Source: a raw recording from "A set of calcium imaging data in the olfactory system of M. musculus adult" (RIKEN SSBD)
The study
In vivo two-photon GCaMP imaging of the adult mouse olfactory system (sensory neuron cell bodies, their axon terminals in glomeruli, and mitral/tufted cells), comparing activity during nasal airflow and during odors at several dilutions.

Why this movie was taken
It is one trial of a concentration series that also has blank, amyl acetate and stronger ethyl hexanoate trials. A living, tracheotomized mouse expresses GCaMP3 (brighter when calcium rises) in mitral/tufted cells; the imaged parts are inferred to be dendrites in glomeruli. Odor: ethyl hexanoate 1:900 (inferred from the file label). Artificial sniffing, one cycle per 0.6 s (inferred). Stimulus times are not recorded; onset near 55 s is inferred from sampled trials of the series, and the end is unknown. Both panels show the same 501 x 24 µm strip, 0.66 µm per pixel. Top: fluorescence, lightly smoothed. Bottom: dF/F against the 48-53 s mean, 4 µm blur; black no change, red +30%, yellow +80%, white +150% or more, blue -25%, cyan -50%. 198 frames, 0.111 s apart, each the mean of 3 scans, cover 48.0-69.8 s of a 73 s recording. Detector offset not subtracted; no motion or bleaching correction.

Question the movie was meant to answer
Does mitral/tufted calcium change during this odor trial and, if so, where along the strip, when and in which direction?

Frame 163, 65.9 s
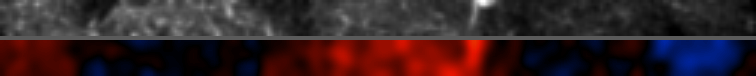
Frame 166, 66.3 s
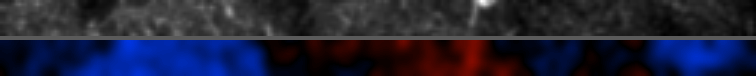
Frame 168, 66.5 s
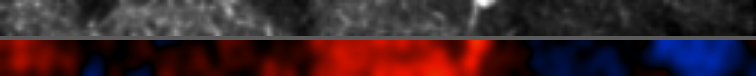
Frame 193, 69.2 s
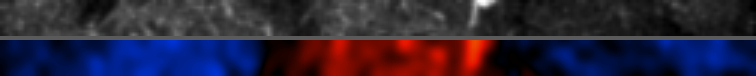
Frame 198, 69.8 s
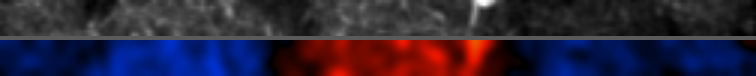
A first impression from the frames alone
After about two near-silent seconds the first responders pulse again, growing with each sniff. Seen: tufts fall to about 3% at 63.8 s and stay near reference, then pulse at 17% at 65.9 s, 27% at 66.6 s, and up to 37% at 69.0 s, far above their pre-odor swing of about 5%. The last pulse is 32%. Inference: residual odor washing out should give shrinking pulses without a silent interval. Recovery from inhibition or adaptation, odor desorbing from mucus onto recovering receptors, or a sensitised response to plain airflow fit better. This could be a short-lived memory of the odor expressed only when air moves.

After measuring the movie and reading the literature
Glomerulus quiets, then pulses again after odor response
In one mouse, one patch of output-neuron dendrites in the smell centre lost its odor response and later answered each artificial sniff again, in 4 of 4 odor trials and not in 1 no-odor trial; it had gone truly quiet in between in 3 of the 4.

No odor sensor, sensory-axon recording or pause of airflow exists for these trials, so why the pulses return is untested. That they return is clear.

Mitral and tufted cells send dendrites into glomeruli, each fed by one receptor type. With ethyl hexanoate 1:900 the central glomerulus (C) responds, fades and reaches reference at about 63.6 s. It stays within a few percent for about 2.4 s, then pulses with each sniff: 0.17 at 65.9 s, 0.28 at 66.6 s, 0.37 at 69.0 s, 0.32 last. Six of seven steps from 65.4 s go up. Pulse swing grows mostly before 66.6 s; afterwards the floor rises more than the swing. The grey panel shows the same and there is no measurable motion. Averaging three scans per frame may distort single peaks, but not the cycle means. Only one of the two early flanking processes clearly takes part.

C rebounds in 4 of 4 odor trials and 0 of 1 blank. This is one glomerulus in one mouse, one trial per condition. A truly quiet gap precedes it in 3 of 4; with amyl acetate C is low but still pulses above its baseline amplitude.

In 3 of 4 trials C had already lost its response while neighbours were still active. The reader's argument that residual odor must give shrinking pulses without a gap therefore fails for a glomerulus that strong odor silences. In the movie in question, though, C fell together with the others.

I favour recovery from adaptation or inhibition with some odor still present, at about 50%. Residual odor is visible in neighbour D only at 1:100; at 1:900 and 1:300 D ends below baseline. A bulbar OFF response (about 30%) is supported by C rising as suppressed neighbour B recovers in 2 of 4 trials, but in the other 2 the relation reverses. A leak or valve event (about 15%) stays open: onset here is about 1.5 s later than in the other odor trials, yet the rebound comes at a similar clock time in all three ethyl hexanoate trials. An odor memory expressed by airflow has no specific support. Rebound size does not follow dose. After 1:100 the pulses are half a cycle out of phase, seen in a single trial.

The nearest paper opened, PMC13066794, already reports post-odor activity in mouse mitral/tufted dendrites, and PMC11908152 reports loss of response at high concentration. What is left as new is their apparent combination in one glomerulus, followed sniff by sniff. The source paper could not be read and may show it. An odor detector at the nostril and axon imaging of C would decide.

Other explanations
1. Bulbar OFF response: release from inhibition without residual odor, about 30%. For: published in mouse M/T glomerular dendrites; C rises as suppressed glomerulus B recovers in 2 of 4 odor trials (r 0.90 at 1:900, 0.92 at 1:300). Against: the relation is reversed in the other 2 of 4 (r -0.78 at 1:100, -0.51 amyl acetate), so a release shared with B is not general. Plain-airflow amplitude of C is only 0.02-0.06, the rebound 0.08-0.22. Private release within C is not excluded.
2. Second odor puff, valve switching or leak seen only by C, about 15%. For: no odor trace; odor onset here is about 1.5 s later than in the other 3 odor trials (56.5 vs 55.0 s), so delivery timing varies; rebound starts at a similar clock time, 65.5-66.5 s, in 3 of 3 ethyl hexanoate trials despite that shift. Against: gradual growth, 0 of 4 other glomeruli re-respond at 1:900, and amyl acetate rebounds at about 62 s.
3. Sensitised airflow response / short memory of odor, about 4%. Sniff-locked in 4 of 4, but nothing separates it from residual odor, airflow was never paused, and the blank shows none.
4. Motion, focus, bleaching or display, under 1%: zero shift, opposite-sign neighbours, grey-panel agreement, flat blank.

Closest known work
- PMC13066794 (opened, passages), nearest: mouse M/T glomerular dendrites imaged by two-photon show OFF responses after 5 s odors, inverted relative to ON responses and lasting seconds, attributed tentatively to release from inhibition; its discussion also mentions transitions from ON excitation to OFF activation. It cites Patterson 2013, odor afterimage, not opened (my guessed id failed). Left as new: sniff-by-sniff regrowth in the same ON-responding glomerulus after a collapse, at three doses; that paper says concentration scaling remains to be tested.
- PMC11908152 (opened, passages): sensitive M/T glomeruli often lose response at high concentration, explained by inhibition. Same logic for the collapse; passages read show no rebound.
- PMC3578271 (opened, passages): OFF responses tracking odor end, in juxtaglomerular neurons.
- PMC6397952 (opened, passages): M/T cells signalling concentration decrements across sniffs.
- PMC8059884 (opened, passages): diverse glutamate dynamics on M/T dendrites.
- PMC5890244 (opened, passages): nothing relevant found.

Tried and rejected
- Motion/focus: zero shift. Display: grey panel agrees.
- Processing as cause: each frame averages 3 scans (0.111 s) and is blurred 4 um; about 5.4 frames per sniff can distort single peak heights, but cycle means and fitted amplitudes give the same rebound. The 48-53 s reference cannot create it, since grey fluorescence shows it. The excerpt ends at 69.8 s, so its end is unseen; un-averaged scans were not available.
- Changed sniff rhythm: glomerulus B keeps 0.600 s rhythm and phase at 1:900.
- Shared release with B: true in 2 of 4, reversed in 2 of 4.
- Dose-ordered rebound: not found (late cycle mean 0.25, 0.44, 0.47 at 1:900, 1:300, 1:100; amplitude 0.097, 0.130, 0.077).
- 1:100 phase with a self-fitted 0.5945 s period discarded; repeated at 0.6003 s.
- A check output was cut short; missing 1:100 values come from checks.

